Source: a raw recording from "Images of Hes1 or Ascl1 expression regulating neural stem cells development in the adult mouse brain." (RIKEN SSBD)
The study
The authors study the bHLH transcription factors Hes1 and Ascl1 in quiescent and active adult mouse neural stem cells, imaging luciferase fusion reporters in living brain slices.

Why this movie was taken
It is the one subventricular-zone recording for the Ascl1 reporter; a separate one exists for Hes1, and brightness cannot be compared between them. A 150 µm coronal slice is kept in collagen with 1 mM luciferin at 37 °C. Top left: Luc2-Ascl1 bioluminescence (grey), reporting Ascl1 protein level. Top right: the same in green, with Nestin-mCherry (magenta), marking neural stem cells. Bottom left: transmitted light. Bottom right: unknown channel, probably fluorescence. Channel identities are inferred, not labelled. The circle is the edge of the optical field. 54 frames, 15.5 min apart, 0 to 13 h 43 min; by protocol, imaging follows 6 h in culture. No stimulus is recorded. Each luminescence frame sums 14.5 min, blurring faster changes; the other channels are 100 ms exposures taken just after. Luminescence was despiked, median-filtered, blurred and enlarged 2x; one-frame specks are noise. Contrast is fixed; drift and overall brightness are uncorrected. Panels are 512 px wide, 1.31 µm per pixel (uncertain).
Question the movie was meant to answer (inferred): where is Luc2-Ascl1 signal found relative to Nestin-mCherry, and how does it behave over time in individual spots?

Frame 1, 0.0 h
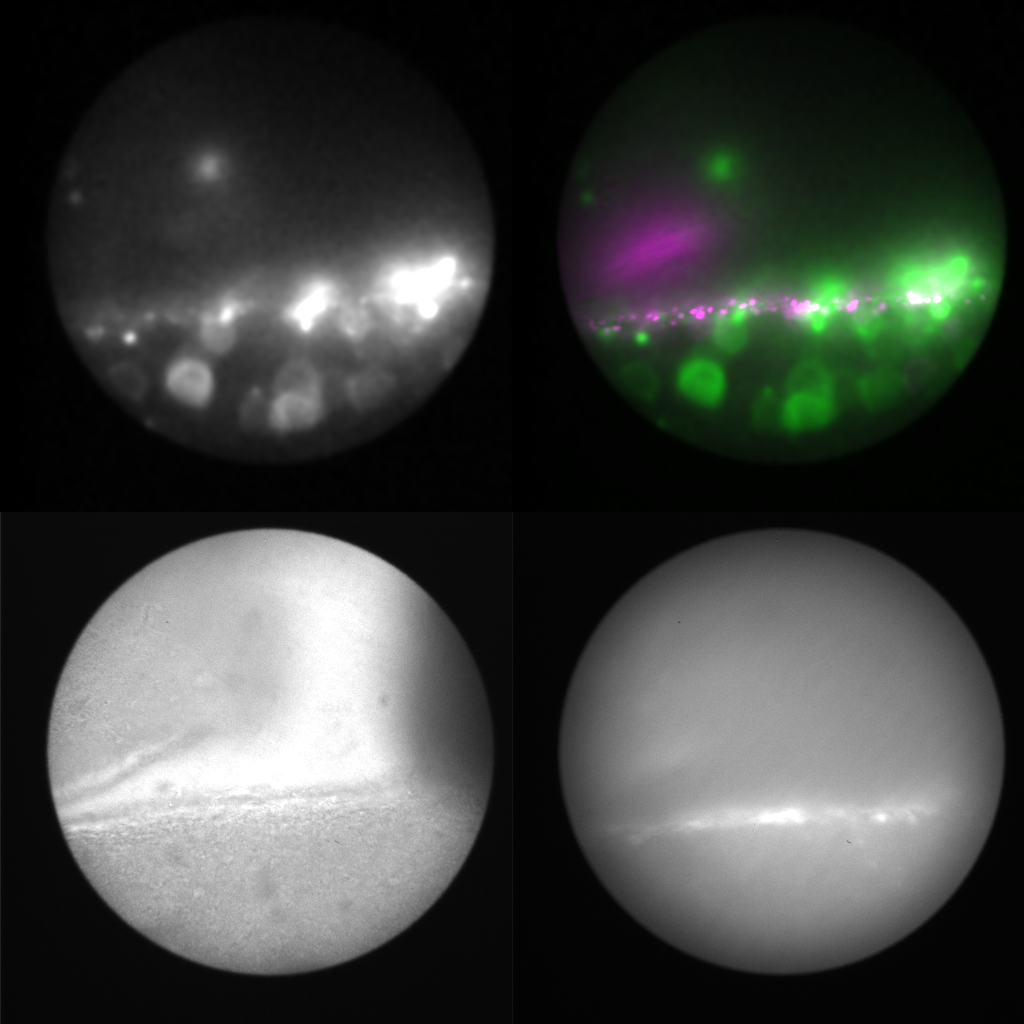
Neural stem cells (NSCs) line the wall of the adult lateral ventricle, where they can stay quiescent or activate and produce dividing progenitors and then neuroblasts. In other work, Hes1 represses Ascl1 in quiescent NSCs, while activated cells and transit-amplifying progenitors accumulate Ascl1, which drives proliferation and neurogenesis. Ascl1 is short-lived and can oscillate over roughly 2–3 h, so the fusion reporter should follow its rise and fall here, though light output also depends on ATP, oxygen and luciferin.

The slice preserves a ventricular cleft, with granular parenchyma beneath its wall. Nestin-mCherry cells form a thin, beaded row along that wall; the diffuse Nestin patch across the cleft is probably the opposite wall, out of focus. Ascl1 is already high but uneven: two intense clusters sit on or beside the Nestin row, the larger toward one end, while long Nestin-positive stretches carry little signal. Those stretches may hold quiescent cells, with activated NSCs or their progeny grouped in the clusters, but saturation and blur prevent assignment to single cells. The rounded, partly ring-like signals in the parenchyma are about 60 µm across, too large for single cell bodies, so they are probably Ascl1-expressing cells or groups outside the focal plane. One frame cannot show whether any source is oscillating.

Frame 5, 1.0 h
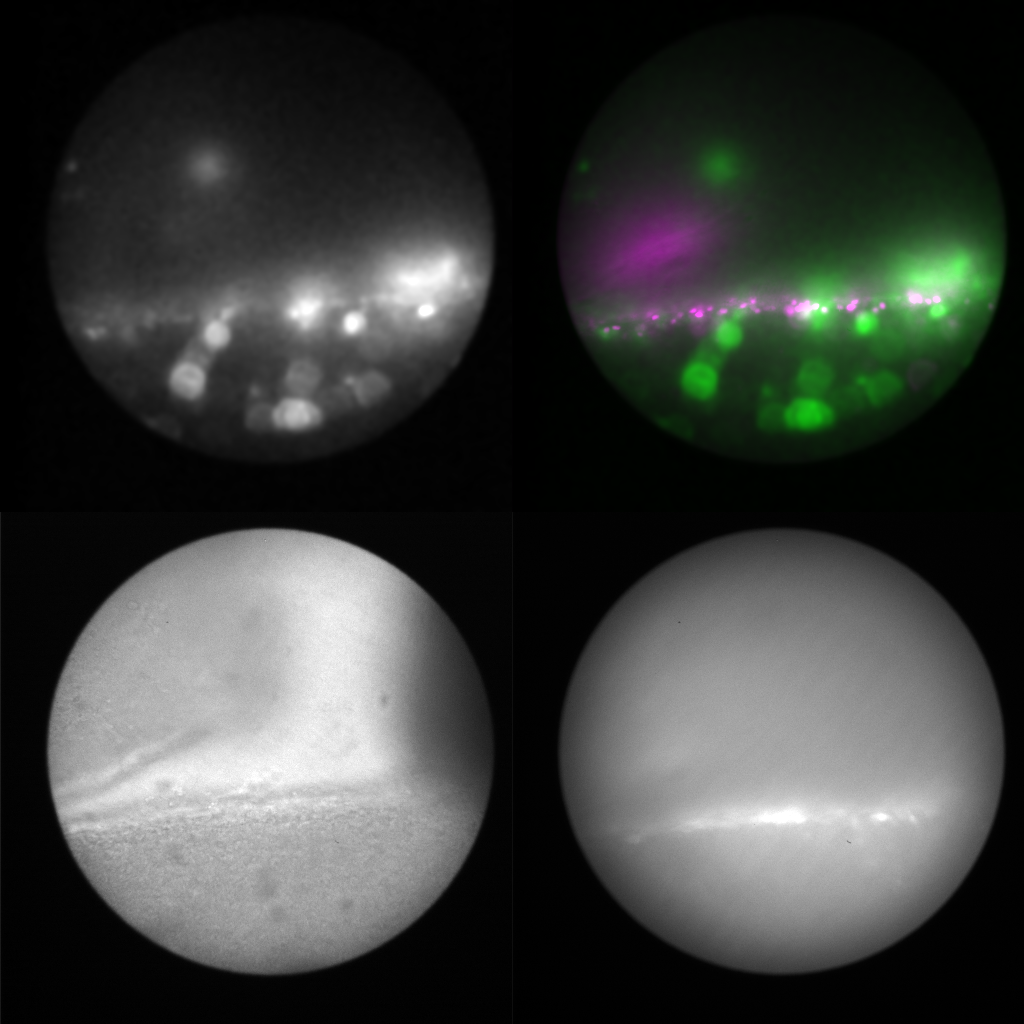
Two processes probably overlap in this hour: the tissue shifts relative to the focal plane, and the brightest Ascl1 sources lose light. The parenchymal discs narrow together (one from roughly 60 to under 50 µm), and two sources just beneath the Nestin row contract into compact, brighter spots. This supports the earlier idea that the discs are out-of-focus cells or small groups. The slice has probably settled or warmed, so the brightening of these spots is not by itself evidence of rising Ascl1.

The two large clusters on the wall dim steadily from the first interval, and a compact source emerges from the fading glare of the larger one. Since their light fades without visibly spreading, defocus alone seems insufficient. Ascl1 may be degrading faster than it is replaced, possibly the falling phase of a pulse, but declining luciferin, ATP or oxygen could also dim them. The Nestin-mCherry row stays nearly unchanged, so stem-cell layout is stable while Ascl1 output varies.

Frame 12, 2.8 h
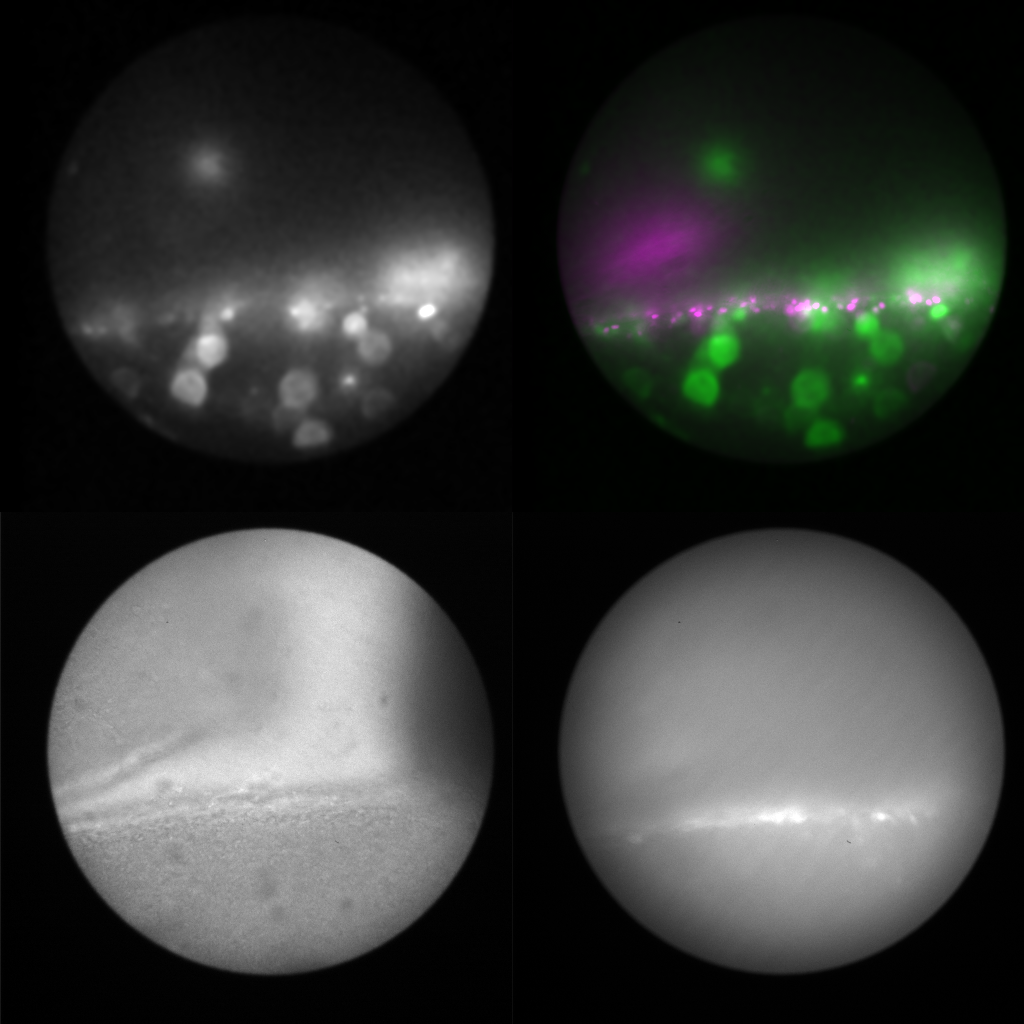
One Ascl1 source now appears to pulse, while others move. Just beneath the Nestin row, near the large cluster, a compact source loses about 40% of its light by 2.1 h and regains most of it by 2.8 h, in place and at a constant width near 28 µm. Defocus would change its width and luciferin loss would not reverse, so Ascl1 probably fell and was replaced, as its short half-life allows (about 20 min for most bHLH factors; PMC4523821).

One disc just under the Nestin row shifts about 20 µm deeper. Further in, overlapping discs separate, while a compact source stays put as a neighbouring disc leaves it. The Nestin-mCherry row hardly moves, so whole-slice drift cannot explain this. In other SVZ slices stem cells and Ascl1-positive progenitors stayed still while neuroblasts moved (PMC2780296), so early neuroblasts are more plausible than transit-amplifying cells; oligodendrocyte precursors or local tissue deformation remain possible. My earlier account of common settling is incomplete: individual sources also shift. The bright parenchymal patch fades largely as its discs separate, so that loss need not mean falling Ascl1.

The large wall cluster dims further, while the saturated source at its edge holds or brightens slightly. This divergence also argues against uniform luciferin loss as the sole cause.

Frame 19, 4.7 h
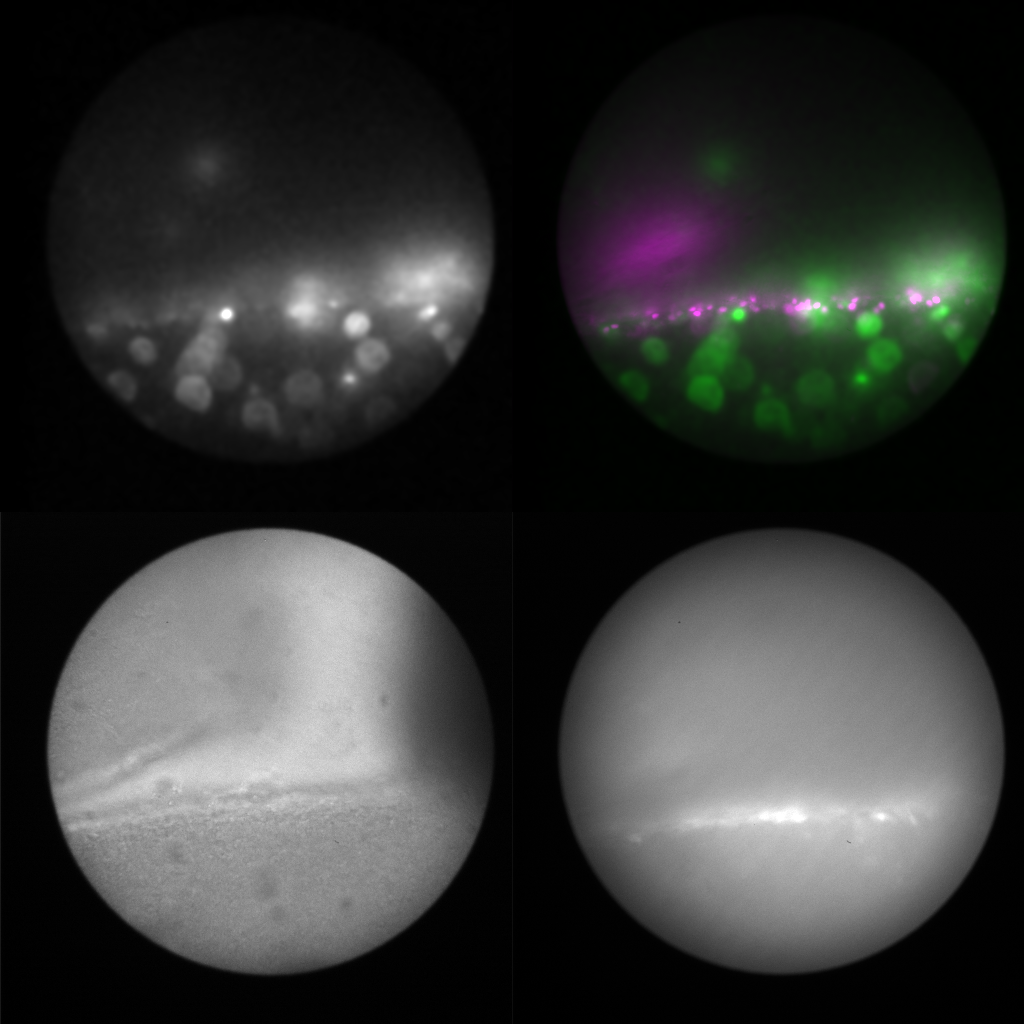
The source just beneath the Nestin row, near the large cluster, completes a second Ascl1 pulse. It peaks at 3.1 h, dips by about a quarter near 4.0 h and recovers fully by 4.7 h, fixed in place at about 30 µm wide, while the surrounding haze declines smoothly. The last two peaks are about 2.3 h apart, which fits the 2–3 h Ascl1 oscillation seen in cultured neural stem cells (PMC4523821), although two cycles are few.

Some Ascl1-expressing cells are probably also moving and changing depth. Toward one end of the wall, a compact source appears just beneath the row at 4.1 h, then shifts about 15 µm deeper and swells into a disc roughly 30 µm wide by 4.7 h. This is how a small source leaving focus would look, which strengthens the reading of the discs as defocused cells. Transmitted-light landmarks stay nearly fixed, making local tissue deformation less likely; a motile neuroblast is possible, but identity remains open.

On the wall, the source beside the large cluster stays intense to about 3.6 h, then dims in place without widening, while another compact source further along brightens by about 4 h and persists. These opposite trends fit Ascl1 dynamics that are not synchronised between cells. Stable Nestin signal still marks a largely fixed stem-cell row.

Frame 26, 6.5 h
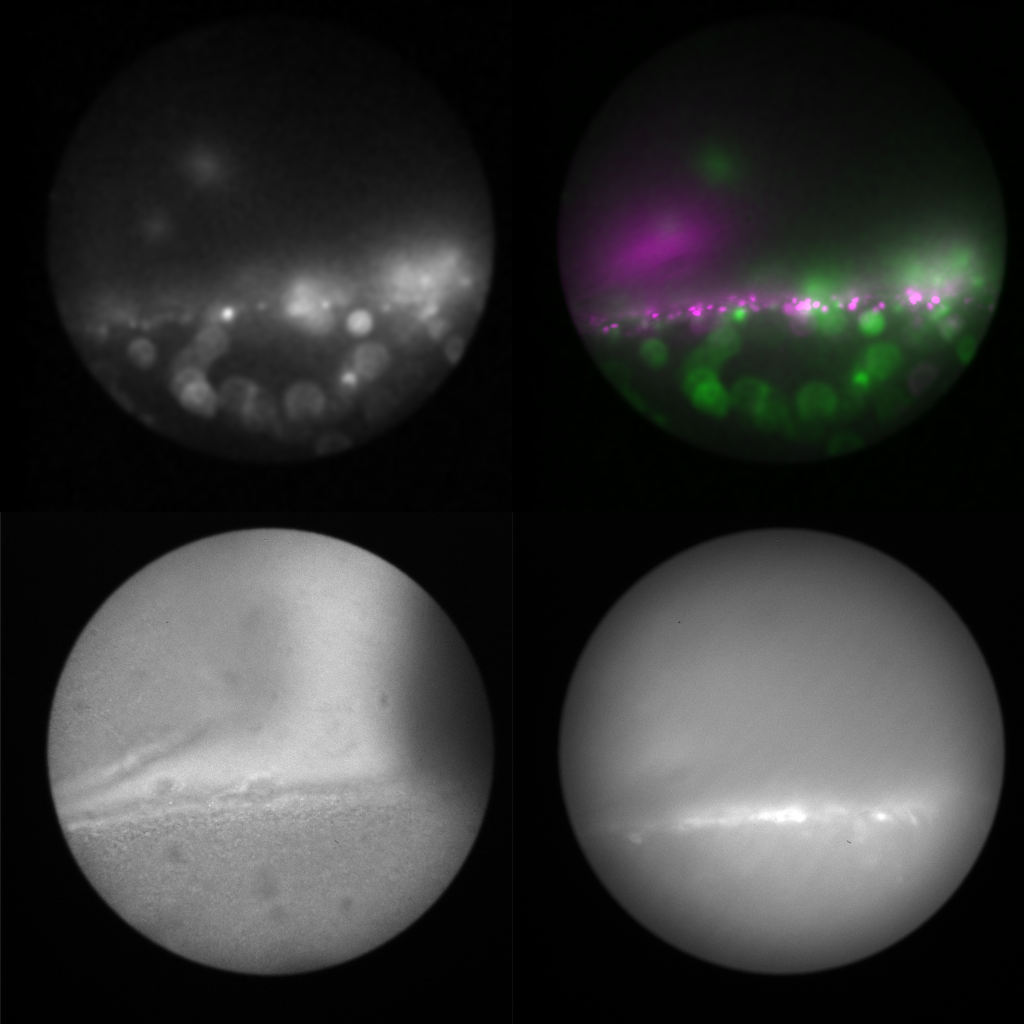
The pulsing Ascl1 source just beneath the Nestin row reaches a third maximum near 5.2 h, about 2.1 h after the last, then declines only slowly. Its width stays near 30 µm throughout, so a changing Ascl1 level still explains it better than focus, but this cycle lacks the deep trough of the earlier ones by 6.5 h.

Below the wall, Ascl1-expressing cells continue to disperse, mostly away from it. A faint disc travels roughly 35 µm over 1.8 h, joining its deeper neighbours, while another moves about 15 µm deeper. Both stay similarly wide, suggesting movement mainly within one plane. Nearby sources and tissue landmarks hold position, so selective migration still fits better than slice drift. At about 20 µm per hour this is slower than SVZ neuroblasts in other slices (60–83 µm per hour; PMC2780296), so a slow neuroblast or an oligodendrocyte precursor remains possible.

On the wall, the compact source near the chain dims gradually in place by about a fifth, as does, more strongly, the one beside the larger cluster. Along the Nestin-positive stretch a pair of weak Ascl1 points becomes distinct as others fade, and a faint source emerges over the opposite Nestin patch. So the seemingly Ascl1-poor stretch is not uniformly silent.

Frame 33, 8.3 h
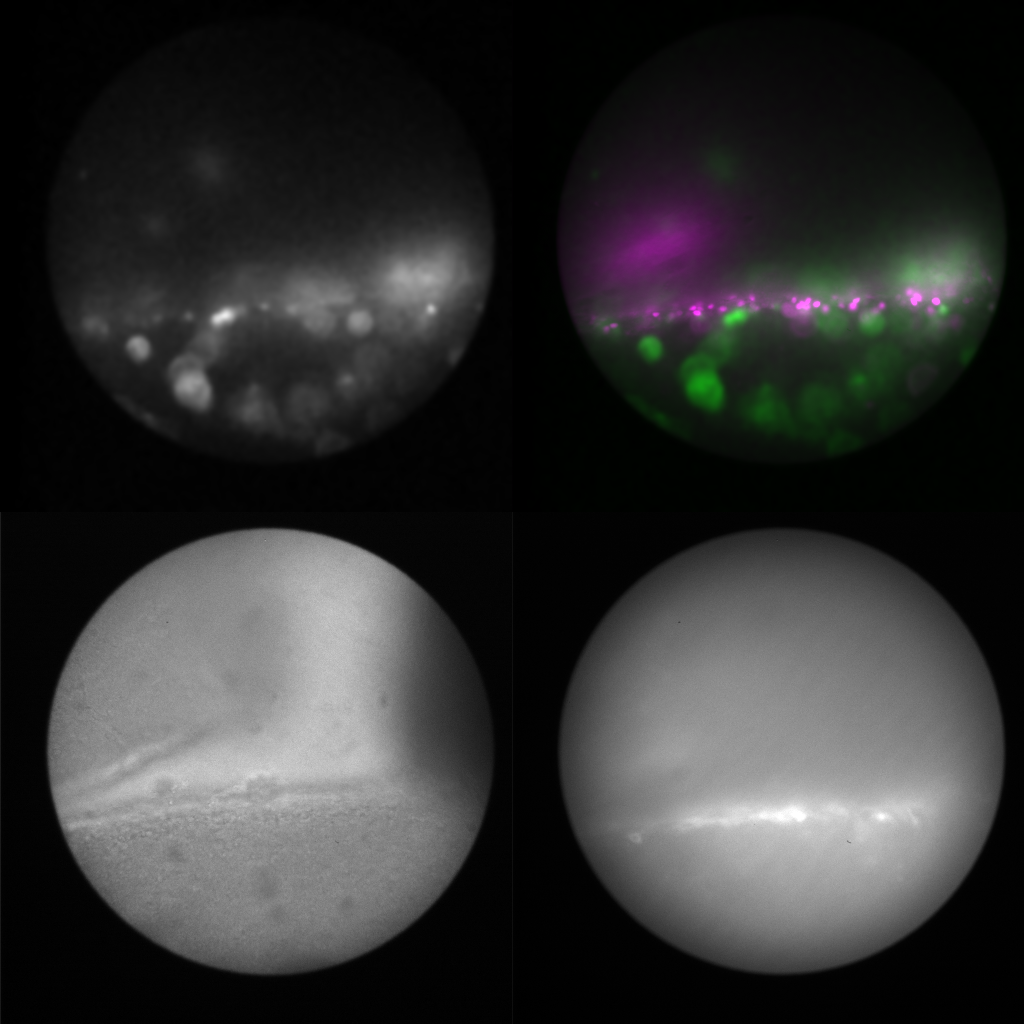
Ascl1 output now diverges clearly between neighbouring cells, which probably reflects each cell's own balance of Ascl1 synthesis and degradation. The pulsing source beneath the row holds until about 7.2 h, then loses roughly a third of its light at unchanged width: a longer fall than its earlier ones. Over the same time the compact source at the wall end of the chain, no longer saturated, gains about a quarter by 8.0 h, also at unchanged width.

The smaller wall cluster fades, leaving haze and a disc beneath it, and several parenchymal sources on that side also dim. At the far end of the chain, one disc brightens progressively to about 7.8 h while keeping roughly the same width, so rising Ascl1 explains it better than focus. A neighbouring isolated disc brightens mostly between 7.2 and 7.8 h and narrows; its total light also rises by more than a third, so Ascl1 probably increased even if its depth changed too. Shared luciferin or oxygen loss cannot explain these opposite trends, though it may add to the dimming.

The compact source at the wall end of the chain elongates by 8.3 h into two touching peaks. A second cell may have switched on Ascl1 or moved alongside; division is possible but not resolved. Nestin-mCherry stays in place.

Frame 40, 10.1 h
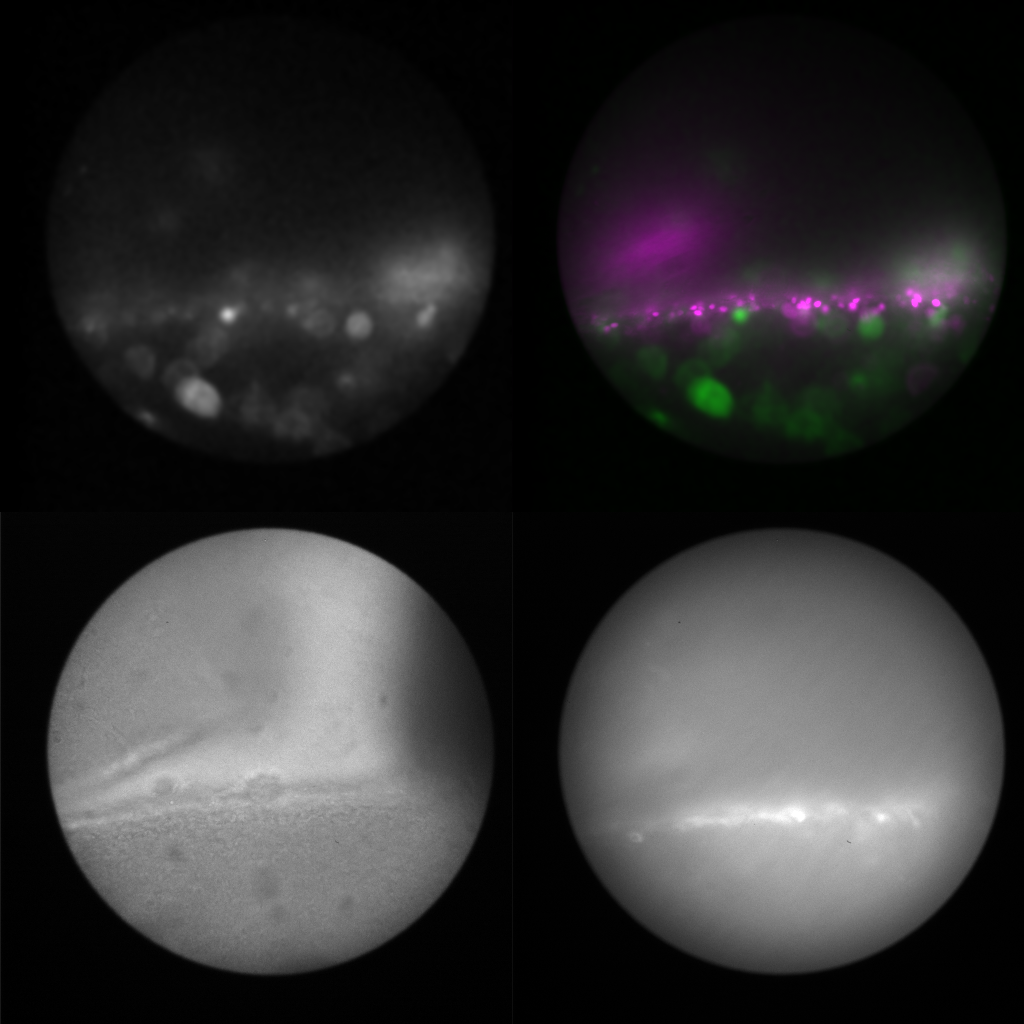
Ascl1 output diverges further, and the pulsing source beneath the Nestin row turns upward again. It bottoms out at about 8.8–9.3 h, then gains about a quarter or more by 10.1 h while nearby discs and the wall haze fade. Resynthesis of Ascl1 fits this better than focus, because its width changes little, and no slice-wide recovery of luciferin or oxygen accompanies it.

The isolated disc that brightened earlier travels about 15 µm away from the wall, dimming and widening from about 28 to 40 µm. Its total light falls by more than half, and widening alone should only spread light, so falling Ascl1 probably adds to a change in depth. The bright disc at the far end of the chain shifts about 15 µm away from its faint neighbour and looks oval by 10.1 h, perhaps because two cells overlap. It stays bright while several neighbours fade, consistent with sustained Ascl1.

On the wall, one of the two touching peaks disappears by about 8.8 h, leaving a single compact source. The second cell may have lost Ascl1 or changed depth, so this pair gives no support for division. Near the large cluster, a point source becomes elongated and nearly two-lobed by 9.3 h and stays so; a neighbour switching on Ascl1, a cell arriving alongside, or division could explain it. Nestin-mCherry remains fixed.

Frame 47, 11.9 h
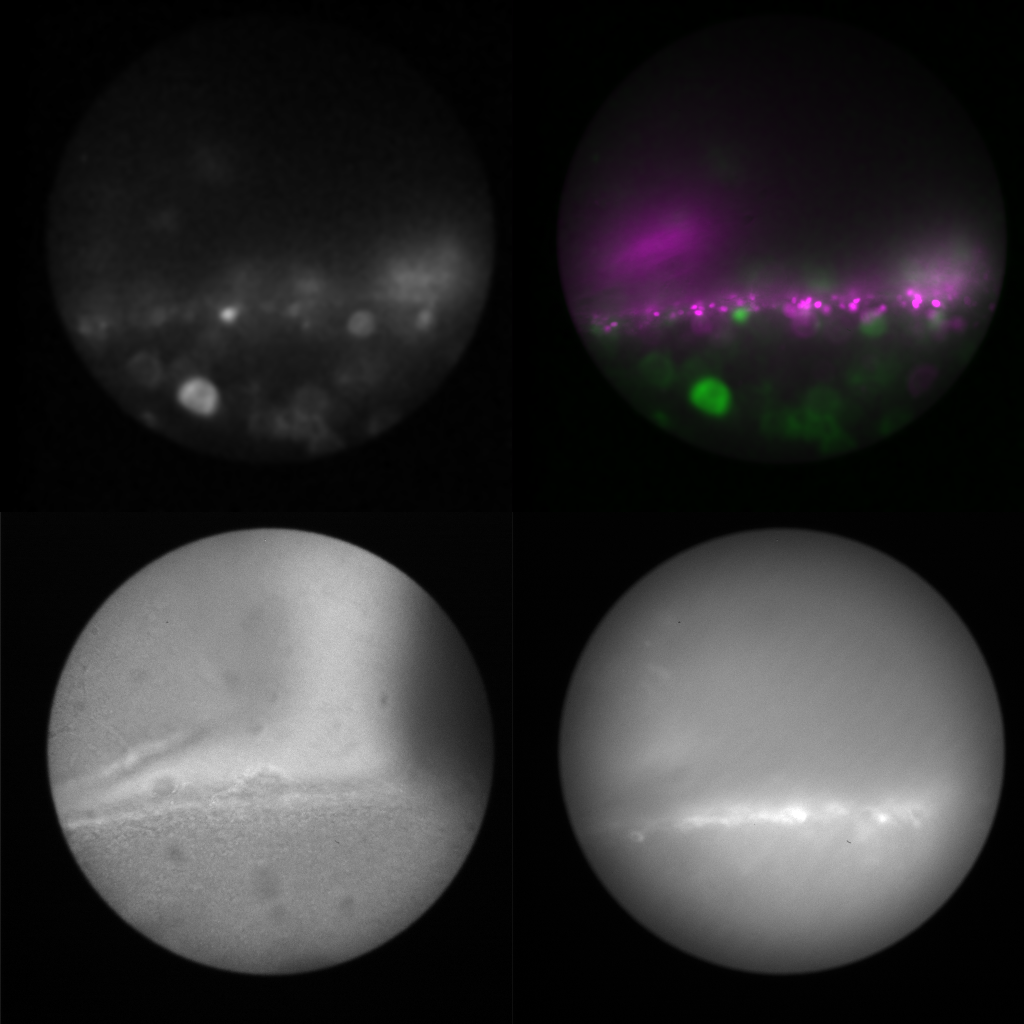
Most Ascl1-expressing cells now lose light, but one completes a further pulse and two stay bright. The source just beneath the Nestin row, near the large cluster, climbs to a maximum at about 10.6–10.9 h, then loses roughly 40% by 11.9 h. It keeps its place and its width of about 33 µm, so Ascl1 probably rose and fell again, although the last drop may include a general loss of luciferin, oxygen or cell health.

The compact wall source and the large disc at the far end of the chain hold nearly steady, which suggests sustained Ascl1; neither is saturated now, so a large pulse would have shown. In other work, oscillating Ascl1 accompanies progenitor proliferation, whereas Ascl1 sustained for about 6 h drives cell-cycle exit and neuronal differentiation (PMC4251449); whether these cells differ in fate cannot be seen. Between the two steady sources the linking discs fade almost away. Near the other end of the wall, a faint disc next to the pulsing source is lost by about 10.6 h.

The large disc becomes rounder, so its oval shape may have come from a second source overlapping it. The two-lobed wall source also rounds up and dims by 11.9 h, so neither shape is evidence of division. Nestin-mCherry stays fixed, indicating that the stem-cell row has not dispersed.

